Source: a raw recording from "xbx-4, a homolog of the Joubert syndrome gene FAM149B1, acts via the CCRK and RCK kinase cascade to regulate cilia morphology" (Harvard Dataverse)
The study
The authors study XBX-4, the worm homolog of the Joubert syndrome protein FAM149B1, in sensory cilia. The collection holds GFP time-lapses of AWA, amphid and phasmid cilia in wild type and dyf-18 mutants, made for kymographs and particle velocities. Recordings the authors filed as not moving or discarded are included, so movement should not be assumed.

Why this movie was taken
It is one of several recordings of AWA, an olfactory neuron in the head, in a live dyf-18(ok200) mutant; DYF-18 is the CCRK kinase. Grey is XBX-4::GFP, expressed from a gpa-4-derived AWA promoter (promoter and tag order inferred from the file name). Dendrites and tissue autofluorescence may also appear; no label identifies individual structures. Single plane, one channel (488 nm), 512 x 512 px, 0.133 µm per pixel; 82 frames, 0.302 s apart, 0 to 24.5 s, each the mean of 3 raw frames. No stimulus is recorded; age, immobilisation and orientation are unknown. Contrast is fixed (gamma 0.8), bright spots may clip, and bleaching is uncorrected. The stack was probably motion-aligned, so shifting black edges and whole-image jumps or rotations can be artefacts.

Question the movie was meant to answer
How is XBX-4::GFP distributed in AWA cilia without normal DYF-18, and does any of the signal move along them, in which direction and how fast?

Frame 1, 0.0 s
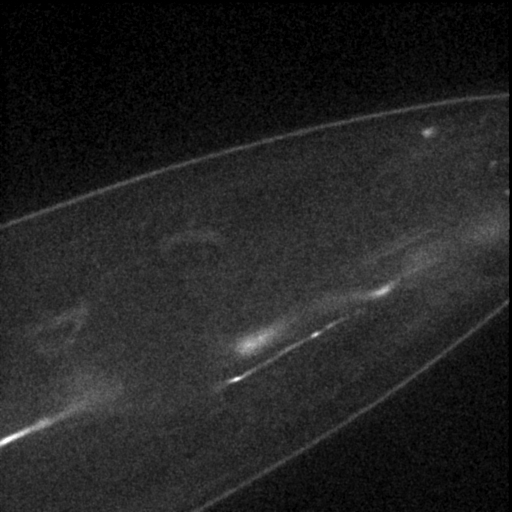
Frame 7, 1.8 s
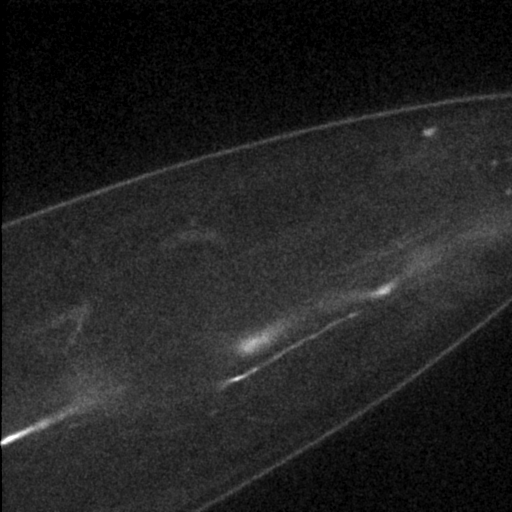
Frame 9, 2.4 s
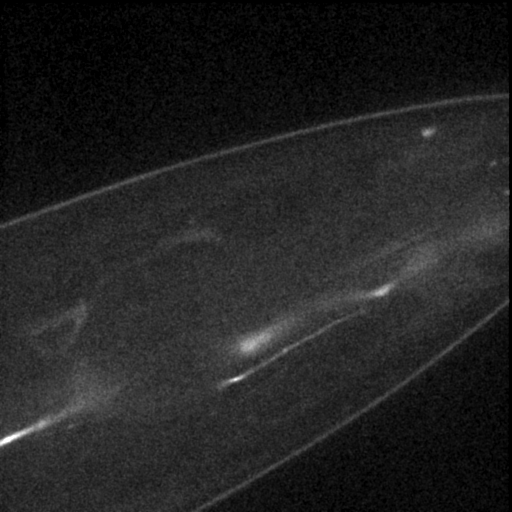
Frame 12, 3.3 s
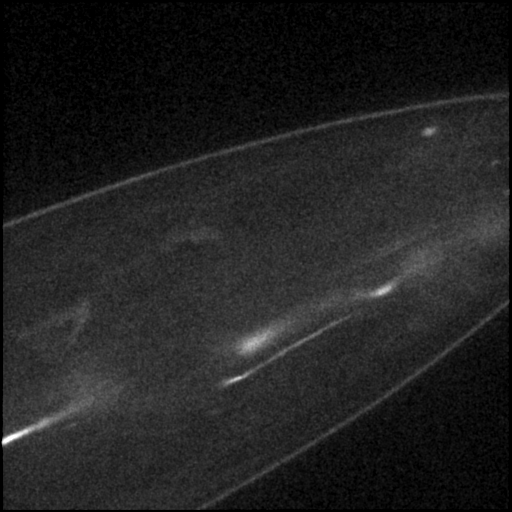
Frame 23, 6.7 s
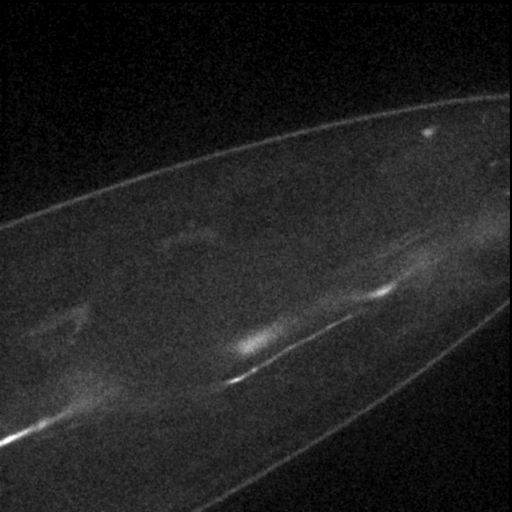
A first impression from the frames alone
XBX-4 packets all run at about 3 µm/s, roughly three times known worm IFT speed. Seen: at least six packets, bright and dim, run the same way at 3.0–3.1 µm/s by the recorded timing, against enriched regions of the neighbouring process that stay put. Established: IFT in other worm cilia reaches just over 1 µm/s. Inference: a single common speed suggests either a time-base error near threefold (each frame is the mean of 3 raw frames, so a factor of three could enter if 0.302 s were the raw interval) or a different transport system, such as dynein-1 or kinesin-3 on dendritic microtubules. Truly accelerated IFT without DYF-18 is the least likely but most novel reading. The earlier summary says the acquisition record does not support a timing error, so the conflict is unresolved.

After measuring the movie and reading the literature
Cilium cargo packets speed up; 3 µm/s unproven
In one mutant worm's smell neuron, packets of a cilium protein move one way along a thin process, apparently slower at its start and then at about 3 µm per second by the movie's stated clock; a second mutant movie shows slow-to-fast movement topping out below 2 µm per second, so movement is solid but the record speed may be a timing error.

The deciding test could not be run: raw timestamps and unaveraged frames are not available, and no movie carries an IFT or cilium marker. About 246 original planes at 0.1 s would confirm the speed; about 740 would refute it.

What is seen: in this dyf-18 animal a thin process carries XBX-4::GFP packets from a bright posterior spot toward the nose. The frame is stable to half a pixel while packets step about seven pixels per frame, all one way, 3-10 noise units above background where placebo tracks give about 1. Four packets are clear, at 2.93-3.03 µm/s by the stated clock; one or two are dim.

'All run at about 3' is too simple. Pooled local speed is 1.45 near the bright spot, 1.95 next, and about 3 from 7 µm along the path. This rests on few events; basal track P0 (2.5±0.4) does not itself show it, and tilt or the bright pool could bias it.

Directed packets appear in 2 of 6 movies, both dyf-18. In 004 speed is 0.7 µm/s along a thick loop, 1.3-1.75 before a bright ball, and 1.75-1.95 in fine processes beyond, over four time blocks. Worm IFT accelerates this way as OSM-3 replaces kinesin-II (PMC11043347, the nearest paper opened). I infer IFT-like transport; motor, cilium identity and any role of DYF-18 are untested. The other four movies show no directed motion along the traced paths; packets 20% above local brightness would have been found. There is no wild-type speed to compare.

Could averaging have made the number? Yes. 3 µm/s occurs in 1 of 6 movies, the odd one out in length: 24.8 s against 68-84 s for all five others. Tripled, it lasts 74 s and speeds become about 0.5 then 1.0 µm/s, ordinary values. Packet smear (about 6.8 px; 7.0 expected for continuous exposure) argues against discarded frames but not against a stack averaged by three before deposit. Bleaching leans the other way: 6% over 82 frames against 14-22% in the others, laser power unknown. Averaging could not have created the motion, its direction or its change along the path, only its scale. I put the time error at about 45% and true near-3 µm/s at about 25%. Movie 004 still exceeds the usual 1.1-1.3 µm/s (established knowledge), so moderately fast transport is the more dependable residue, in one animal.

The deposit states that XBX-4 velocities in AWA were quantified, so movement is not new; the paper could not be opened.

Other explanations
(a) Time-base error x3, the deposited stack having already been averaged by three: about 45%. Not excluded by any test here; raw timestamps needed. Dropped frames (every third kept): <5%, disfavoured by blur, whose single fits are noisy.
(b) Wrong pixel size: about 5%; process width 3.75 px in 003, 4.2-4.3 px in two 004 segments gives no sign that 003 was magnified; width varies with focus, so this is weak.
(c) Non-IFT transport (dynein-1 or kinesin-3 vesicles): about 20%; 2-3 µm/s would suit it (established knowledge, not tested) and the process is unbranched and unlabelled. Against: speed rising with position, in 2 of 2 moving movies.
(d) Registration, drift or noise: <1%.
(e) Genuine near-3 µm/s transport by any motor in this animal: about 25%. An effect of losing DYF-18 is a further untested step: 0 of 2 wild-type movies had measurable motion, and 0 of 3 other dyf-18 movies reached 3 µm/s.
These overlap: (a), (b) and (e) concern the number, (c) the transport system.

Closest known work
Nearest opened: PMC11043347 (Nat Commun 2024), passages read. Same: anterograde trains accelerate beyond the first micron as OSM-3 replaces kinesin-II, earlier and faster in kap-1. Differs: other chemosensory cilia, not AWA, dyf-18 or XBX-4; no 3 µm/s in the passages read. Left as possibly new: slow-to-fast XBX-4 packets in 2 dyf-18 AWA movies with plateaus of 1.75-1.95 and (clock permitting) 3 µm/s.
PMC8692433 (Maurya & Sengupta 2021, source): not openable; velocities quantified per the record, values unseen, so it may already contain this.
PMC7018031: passages read; kinesin-II in vivo about 0.5 µm/s, somewhat below 004's slow segment (0.7).
PMC12158429: passages read; OSM-3 gliding 0.52 µm/s, mutants 0.67-0.87, in vitro.
PMC11217292: passages read; OSM-3 mutants, no fast-IFT match there.
PMC9391949: passages read; dyf-18 and AWA cilia shape, no speed.
PMC11593760: passages read; AWA IFT measured in the proximal stalk only, no matching speed there.
PMC3854969: passages read, nothing relevant. PMC12020746: not openable.
Worm OSM-3 IFT at about 1.1-1.3 µm/s is established knowledge, not read here.

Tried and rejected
Drift/splice check: no jumps or repeated frames. Retrograde tracks: no comparable peak. One speed throughout: rejected by pooled local speeds, though track P0 alone does not show it. Dropped-frame error: disfavoured by blur. Magnification: no support. Photon noise: effective signal 43 in 003, 28-124 in the others; cannot tell 3 from 9 averaged raw frames. A check speed scans for 055, 086, 033 and 029 rose to the edge of the range (whole-frame brightness or focus), so were replaced by the direction-asymmetry test. In 004 the first part of path 004a leaves the structure (lags 0.3-0.5, r 0.12-0.24) and was not used; isolated lag outliers there: 4.84 (004b), -0.63 (004a), and 004c beyond 35 px is dominated by common brightness. Only 5 usable peaks for packet length in 004, so no blur comparison. Searches showed no report of about 3 µm/s in a worm cilium in titles and openings.

